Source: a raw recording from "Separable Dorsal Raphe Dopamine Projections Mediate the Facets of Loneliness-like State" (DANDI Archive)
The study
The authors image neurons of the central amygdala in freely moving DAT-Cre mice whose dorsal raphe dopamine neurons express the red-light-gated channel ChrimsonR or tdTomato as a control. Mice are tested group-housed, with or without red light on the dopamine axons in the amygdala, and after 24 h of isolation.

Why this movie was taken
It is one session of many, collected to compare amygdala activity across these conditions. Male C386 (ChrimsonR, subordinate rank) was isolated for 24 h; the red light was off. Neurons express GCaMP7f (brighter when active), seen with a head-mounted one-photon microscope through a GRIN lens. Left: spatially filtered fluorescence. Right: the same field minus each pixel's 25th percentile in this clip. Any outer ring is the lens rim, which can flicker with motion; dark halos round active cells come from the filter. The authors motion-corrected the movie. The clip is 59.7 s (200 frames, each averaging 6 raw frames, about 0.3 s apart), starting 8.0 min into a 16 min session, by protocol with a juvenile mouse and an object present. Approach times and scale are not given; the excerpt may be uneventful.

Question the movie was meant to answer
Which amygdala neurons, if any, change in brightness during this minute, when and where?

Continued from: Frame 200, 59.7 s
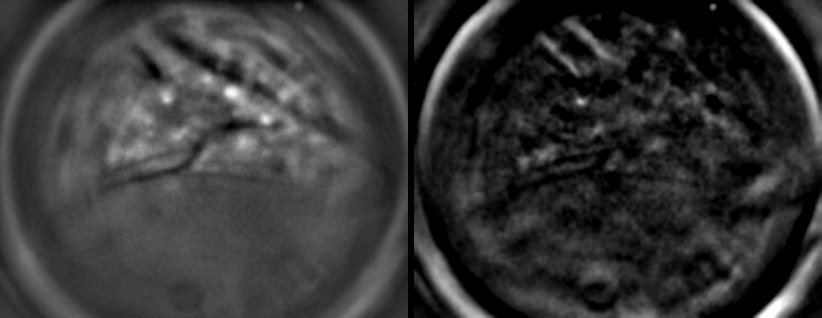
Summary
The central amygdala is a mostly GABAergic nucleus whose neurons inhibit one another [PMC6746550] and shape responses to salient events. Calcium entering a firing neuron brightens GCaMP7f. In this isolated male, with the red light off, at least ten neurons probably fire, mostly at staggered times:
- An upper-flank soma of the long vessel is active at about 2-10 s, and again from 38 s.
- A soma at the short vessel's inner end has three episodes, peaking near 8.4, 35.1 and 52 s.
- A lower-flank soma is active at about 5-21 s and climbs again to 42.0 s.
- A small soma between the short and branching vessels jumps at 11.4-12.0 s, and again near 29.7 s.
- A soma across the long vessel peaks near 20.5 s and halves by about 23.5 s.
- Two neighbours between the vessels rise by 25.5 s, then diverge after 28.8 s.
- A soma beyond the branching vessel rises at about 25-26 s and stays raised to about 42 s.
- A soma by the long vessel's far end is active from 33 to about 38.7 s.
- A soma at the branching vessel's outer end rises from 37.5 s to a peak near 39.9 s and decays slowly.

Most episodes last about 4 to 16 s at half height. In cerebellar axon boutons in slices, jGCaMP7f signals decay in roughly a tenth of a second [PMC12045362]; somata clear calcium more slowly, but such long episodes still suggest sustained or repeated firing.

Tissue repeatedly tilts or refocuses, notably near 16, 25, 38, 43-47 and 58.5-59.7 s, reversing vessel contrast and mimicking shared activity.

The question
Partly answered. The best-supported changes are in single somata that rise or fall independently of the vessels. The small soma's jump at 11.4-12.0 s is abrupt and away from large vessels. The lower-flank soma rises and falls twice, over seconds, with only its brief dips following motion. The neuron by the long vessel's far end climbs during a fairly still period, 33.0-34.8 s. The soma at the short vessel's inner end stays bright through opposite tissue displacements from 48 to 55 s, then halves by about 57.3 s, without clearing completely.

Motion alone looks different: in a group-housed clip from the same mouse, one shared pattern explains about 96% of the brightness variance across the strongest sources, against 32% here. By contrast, the source beyond the long vessel's upper end closely follows vessel and rim brightness and is probably mostly displacement. One whole-population response is not supported, but at least four somata rise within about a second near 38 s, during tissue movement. Exact onsets and the number of active neurons remain unresolved, and no change can be linked to the juvenile, isolation or dopamine.

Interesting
1. Several cells return to activity: the soma at the short vessel's inner end three times, and the lower-flank, upper-flank and small somata twice each. The soma beside the short vessel at 25.5-28.8 s is a different, adjacent cell. Moderate confidence. Extract traces across the whole session with motion regressors, and align them to behaviour video.

2. The cells rising together at 37.5-39.0 s may share an input tied to the animal's movement or approach, or may have been exposed together by refocusing. They then keep a raised signal through several tissue positions, which favours some real calcium. Low to moderate confidence. Test whether the same group co-activates at other movements and approaches.

3. Neighbouring somata diverge at 28.8-31.5 s. Local inhibition could let one cell suppress another, but independent inputs would look the same. Low confidence. Test for negative correlations across the session after removing neuropil and motion, then use paired recordings or single-cell stimulation in slices.

4. Two somata along the long vessel's lower flank look bright in the filtered view throughout. One goes through two large episodes, while the other shows only modest excess. The second may fire tonically, express more GCaMP or buffer calcium strongly; better focus could also explain it. Low confidence about the cause. Compare baseline and transients across sessions, with a calcium-insensitive reference fluorophore, and record tonic firing in slices.

